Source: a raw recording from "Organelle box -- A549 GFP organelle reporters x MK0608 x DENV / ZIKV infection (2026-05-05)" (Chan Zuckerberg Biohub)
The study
Live A549 human lung adenocarcinoma cells carrying one GFP organelle marker and one mCherry virus reporter are filmed with or without dengue or Zika virus, and with MK-0608 (a chemical inhibitor of viral genome replication) or its solvent DMSO.

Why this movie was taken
It is one field of many in a collection comparing organelles across drug and infection arms. This well (C3) is uninfected and has 30 µM MK-0608; uninfected DMSO fields (C2) are its vehicle control. Top left: GFP-TOMM20 (mitochondrial outer membrane), maximum projection that may not span the whole cell depth. Top right: label-free phase, one plane. Bottom left: mCherry pAL40, a dengue infection sensor; from general knowledge, such sensors are anchored in the endoplasmic reticulum and move into the nucleus when cut by the viral protease. Bottom right: merge, GFP green, mCherry magenta. Four frames, at 0, 6, 12 and 18 h after the first; cells can move, divide or detach unseen between them. 0.353 µm per pixel. Spinning-disk confocal; gamma 0.7, fixed contrast, bright parts can saturate; no correction for bleaching, drift or focus.

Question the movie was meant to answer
Without virus but with the drug, do the mitochondrial network, the sensor's distribution and the cell layer change over 18 h, and if so how?

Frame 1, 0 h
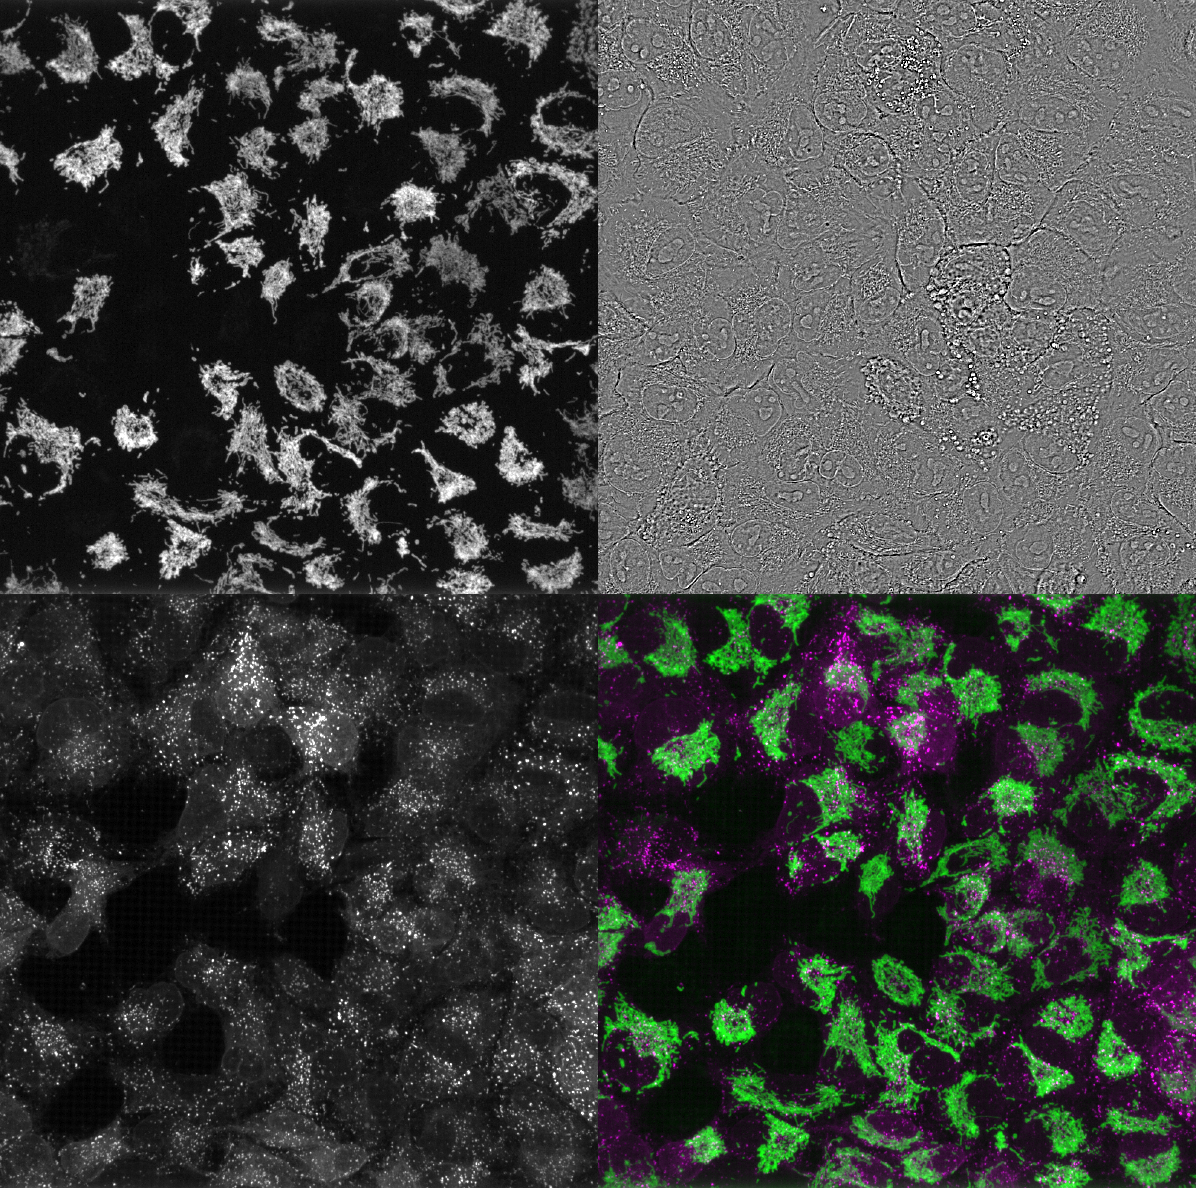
These A549 cells form a crowded epithelial layer in which mitochondria supply ATP and continually fuse, divide and move along microtubules. GFP-TOMM20 marks the mitochondrial outer membrane. The dengue sensor needs viral protease to release it into the nucleus, so without virus it should not concentrate there. MK-0608 (7-deaza-2'-C-methyladenosine) is an adenosine analogue that blocks the viral RNA polymerase. The triphosphate of its close relative 2'-C-methyladenosine also stops the mitochondrial RNA polymerase in vitro (PMC3499576), so this well tests whether the drug alone disturbs mitochondria or growth.

At the first time point, the mitochondria look largely intact: most labelled cells hold dense tubular networks beside or curved around the nucleus, with some longer tubules and short fragments reaching outward. The sensor forms many perinuclear puncta and a dim haze. That haze also overlies nuclei, usually at about nine-tenths of the level beside them and above it in a few strong expressers. Sensor in the ER above and below the nucleus, or some leak, could explain this, so it is a baseline rather than a sign of cleavage. The puncta are probably sensor aggregates or lysosomes. Expression varies: phase shows nuclei and cytoplasm where both reporters are dark, so these areas are weakly expressing or non-expressing cells rather than holes. Cells near the centre, and a second cluster beside the brightest sensor cells, are packed with refractile granules, perhaps lipid droplets or vacuoles, or early stress. Because the exposure time before this frame isn't given, it may not be a drug-free baseline.

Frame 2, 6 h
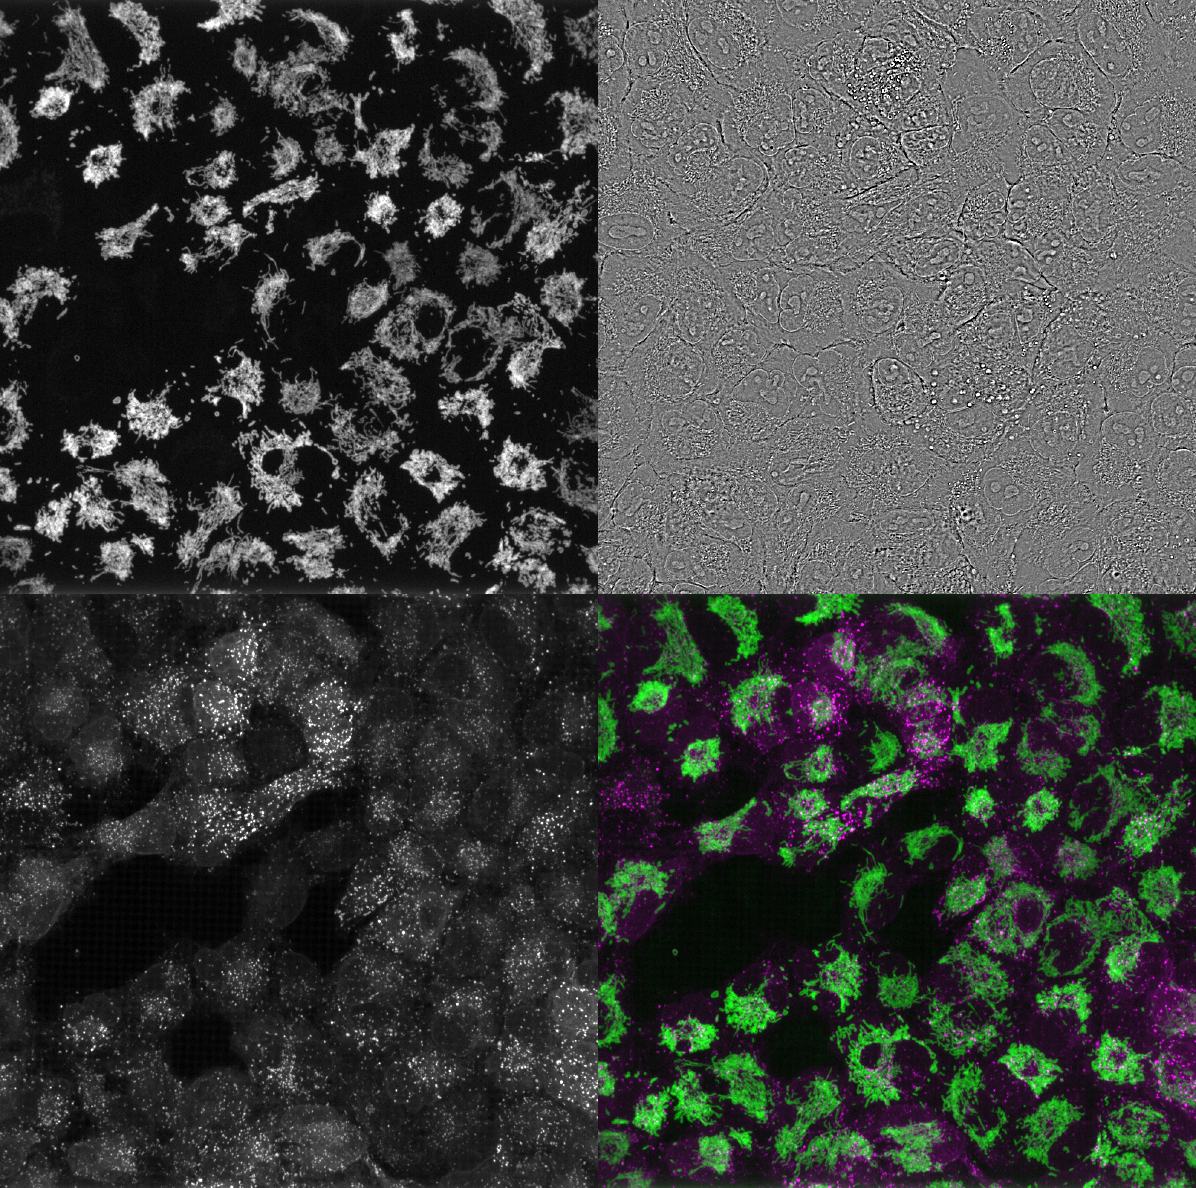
Over these six hours the epithelial layer rearranges but stays confluent. Cells keep crawling and exchanging neighbours, so most mitochondrial networks can't be matched one-to-one with those at 0 h. Reporter-dark areas change shape without expanding: the largest covers about 2,260 µm², against 2,480 µm² before, and phase still shows nuclei and cytoplasm inside it. Cells that express weakly or not at all have therefore probably shifted together rather than the layer opening.

The mitochondria remain abundant and mostly tubular around nuclei, arguing against widespread network collapse. Some cells show coarser, shorter tubules with detached rods, and a few isolated small rings appear, but pieces under 3 µm still make up about 11% of labelled mitochondrial length, as at 0 h. Any tilt toward fission or mild stress is thus confined to individual cells, and cell turnover or focus could also explain it.

The sensor stays as haze and puncta, with no new accumulation in nuclei, consistent with no viral protease. The most granule-packed cell near the centre is no longer recognisable, while a neighbouring granular cell and the separate cluster beside the bright sensor cells persist. Granularity has not spread across the layer, which weakens the idea of spreading stress.

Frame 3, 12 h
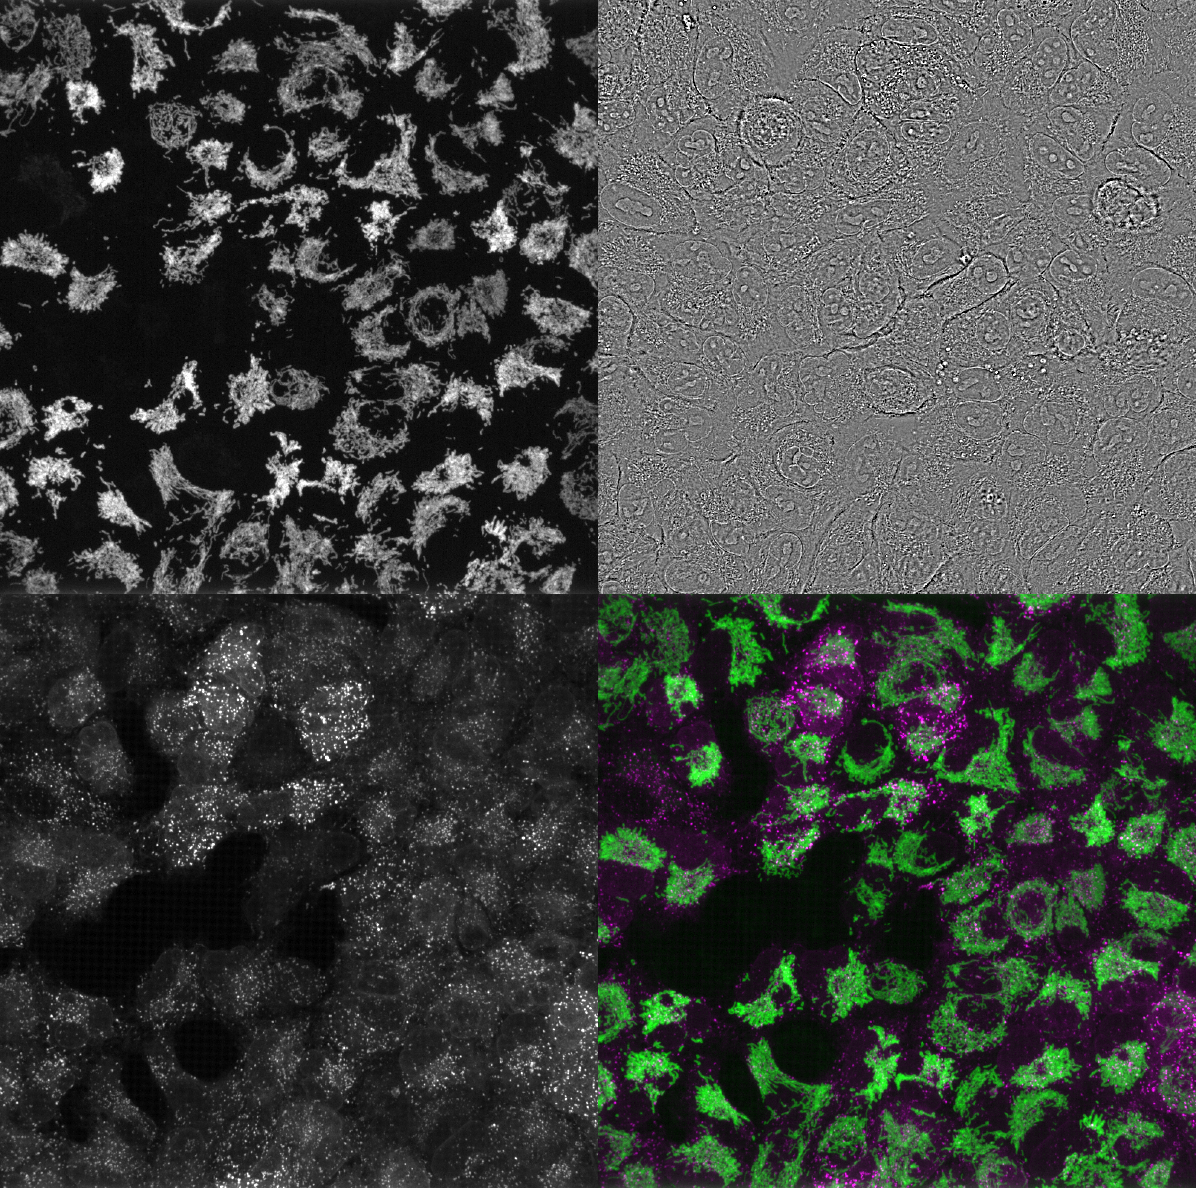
The A549 layer stays confluent and mobile, and the mitochondria have not moved clearly further toward fragmentation. Most labelled cells keep dense perinuclear networks. Several hold long, parallel tubules or curved arrays hugging the nucleus, while detached rods and small rings have not become widespread. That fits ordinary remodelling as cells change shape and squeeze past neighbours.

Two cells have conspicuously rounded up in phase. One belongs to the bright-puncta sensor cohort and carries its mitochondria as tubules spread through a spherical cell, with no flat nucleus visible. It is probably entering mitosis, when adhesion loosens; in other cells mitosis is usually accompanied by mitochondrial fission driven by Drp1 (PMC3542011), so these still-long tubules suggest fission is incomplete here. The other has a coarse, lumpy interior and no rounded TOMM20 network of its own. It could be a mitotic cell that expresses little reporter, or a dying or detaching cell lying above the imaged planes.

The sensor remains haze and puncta without new nuclear accumulation, so there is still no sign of cleavage. Its reporter-dark areas change outline as cells rearrange, with cells still visible inside them. Large granules near the centre are fewer and more scattered and have not spread through the layer, arguing against growing toxicity.

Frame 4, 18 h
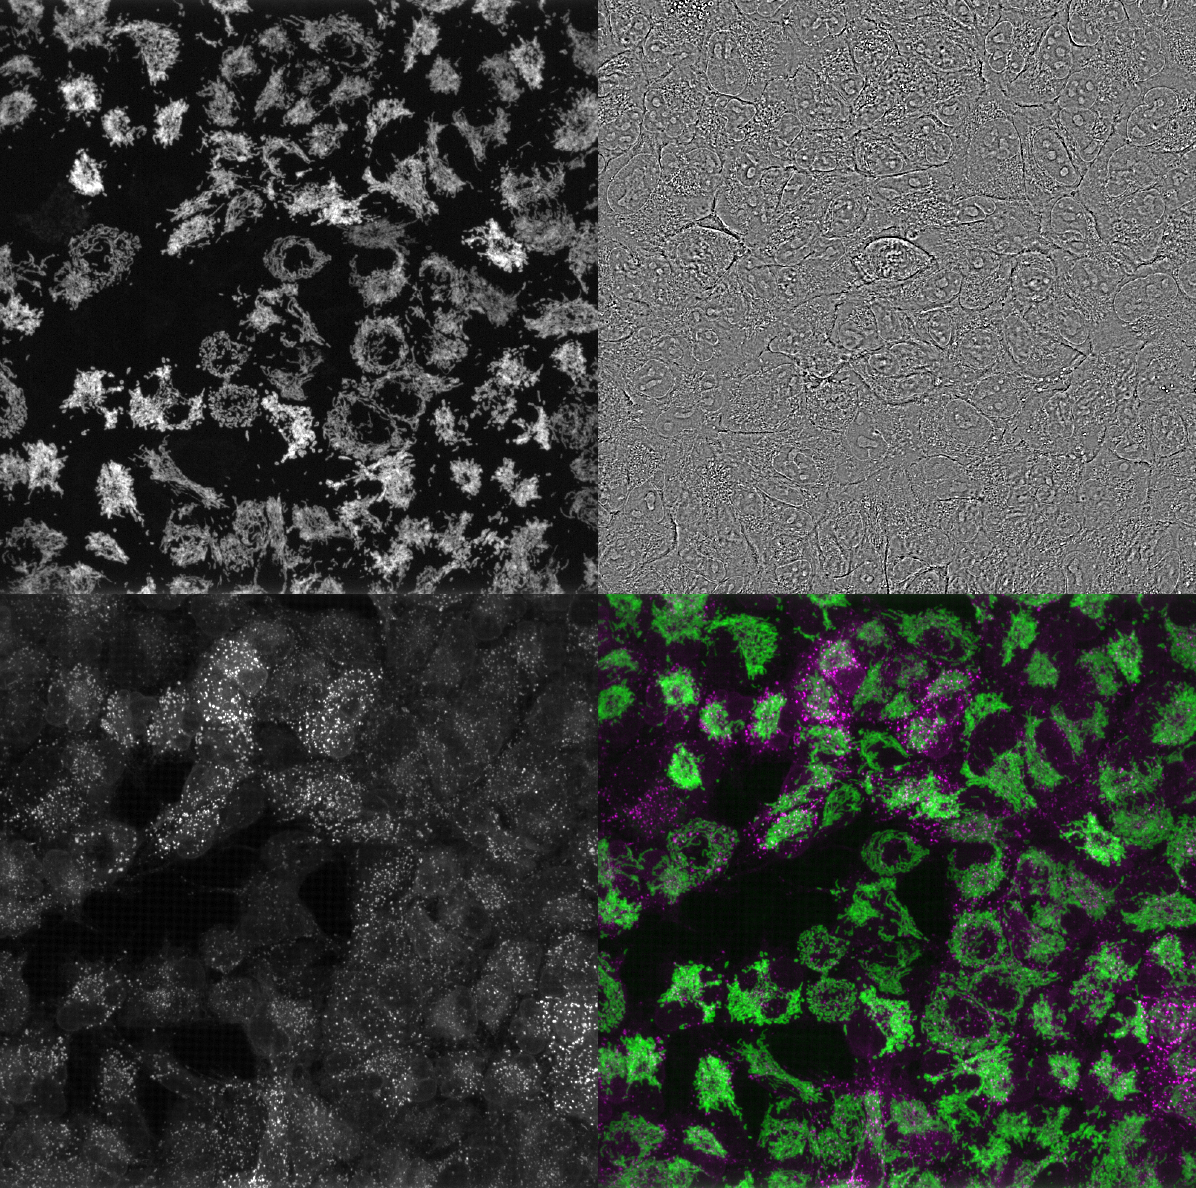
A probable division has been completed: where the round cell with spread mitochondria stood at 12 h, beside the bright-puncta cohort, two small flat neighbours now each hold a nucleus, coarse sensor puncta and a compact TOMM20 network. They are probably its daughters, with mitochondria and puncta shared between them, although the split itself fell between frames. The other round cell of 12 h is gone, with flat cells in its place and its fate unknown. One cell at the reporter-dark patch is now raised, with a phase-bright rim and a ring of mitochondria, perhaps rounding or squeezed by neighbours.

Two other small neighbours near the patch hold similarly dim, short, separate mitochondria. They may also be recent daughters, since mitochondria in other cells are split by Drp1 at mitosis (PMC3542011), but local stress remains possible. Elsewhere, mitochondrial shape is mixed: some cells have short tubules and detached rods, while others keep long parallel bundles or perinuclear rings. Pieces under 3 µm still hold about 11% of labelled mitochondrial length, so no layer-wide move toward fission is clear and networks have not collapsed.

The layer remains confluent, with no sizeable bare area. The sensor remains haze and puncta without evidence of cleavage, and its brightest puncta are dimmer than at the start, by bleaching or turnover. The weakly expressing cell type seen within the dark patch since 0 h still divides it, and the large central granules are no longer prominent.

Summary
These A549 cells form a crowded, migratory epithelial layer whose mitochondria are remodelled by fusion, fission and transport along microtubules. The dengue sensor should not concentrate in nuclei unless viral protease cuts it.

At 0 h most labelled cells held dense tubular networks beside or around the nucleus, and the sensor appeared as perinuclear puncta with a dim haze that also overlay nuclei. Two groups of cells were packed with refractile granules. By 6 h neighbours had rearranged, and a few isolated mitochondrial rings appeared. At 12 h two cells had rounded up, one with its mitochondria spread through a sphere. By 18 h that cell had been replaced by two small, matching neighbours, probably its daughters. Another pair with short, separate mitochondria may also be daughters. Neither split was seen.

The layer stayed confluent, the large central granules became inconspicuous, and reporter-dark areas changed outline while phase still showed cells inside them. Labelled mitochondria came to cover more of the field, from about 50% to 62%, as expected if cells multiply or spread.

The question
The movie answers this partly. The cell layer rearranges and probably grows, and opens no sizeable gaps. Mitochondria differ between cells and remodel, but pieces under 3 µm hold about 11% of labelled length at all four times, and perinuclear networks persist. The most connected networks look somewhat smaller after 0 h, but how much depends on how faint a tubule is counted, so it isn't a firm sign of fission. The sensor shows no progressive move into nuclei. Its brightest puncta dim by about a quarter above the surrounding haze, while the haze itself does not fade.

Three vehicle fields show similar haze over nuclei and an even larger loss of punctum brightness (about 40–50%), so neither needs MK-0608. Mitochondrial coverage rises there too. Those fields began with open spaces and this one did not, so growth and crowding can't be compared fairly. One drug well and one vehicle well cannot settle a subtle effect; that needs more wells, matched density and blinded measurements. Mitochondrial shape alone also doesn't report respiration or mitochondrial transcription, where a close relative of this drug is known to act (PMC3499576).

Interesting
1. Reporter-dark cells stay grouped for 18 h, and many lack both signals. They may be related cells that silenced or never received the reporters. However, a cell near the edge of the field keeps sensor puncta with very faint TOMM20, so the two can vary separately. Grouping is clear; its cause is a guess. Test by tracking lineages, then sorting and genotyping dark cells.

2. A cohort above the dark patch has large, bright sensor puncta in every frame, while many neighbours have fine ones. One member rounds up at 12 h, and at 18 h two small cells in its place both carry coarse puncta, so high sensor load is probably inherited at division. Persistence is clear, inheritance likely from this one case. Test with LAMP1 and ER markers, plus imaging every few minutes.

3. The granule-packed central cells at 0 h lose prominence, while a second cluster beside the bright sensor cells stays granular to 12 h. Vehicle fields hold similar granular cells, so the granules need not come from the drug. They could be lipid droplets or vacuoles that are consumed or cleared, or the cells could have left or died unseen. The central decline is clear, its mechanism very uncertain. Test with a lipid-droplet dye, a death marker and faster imaging.

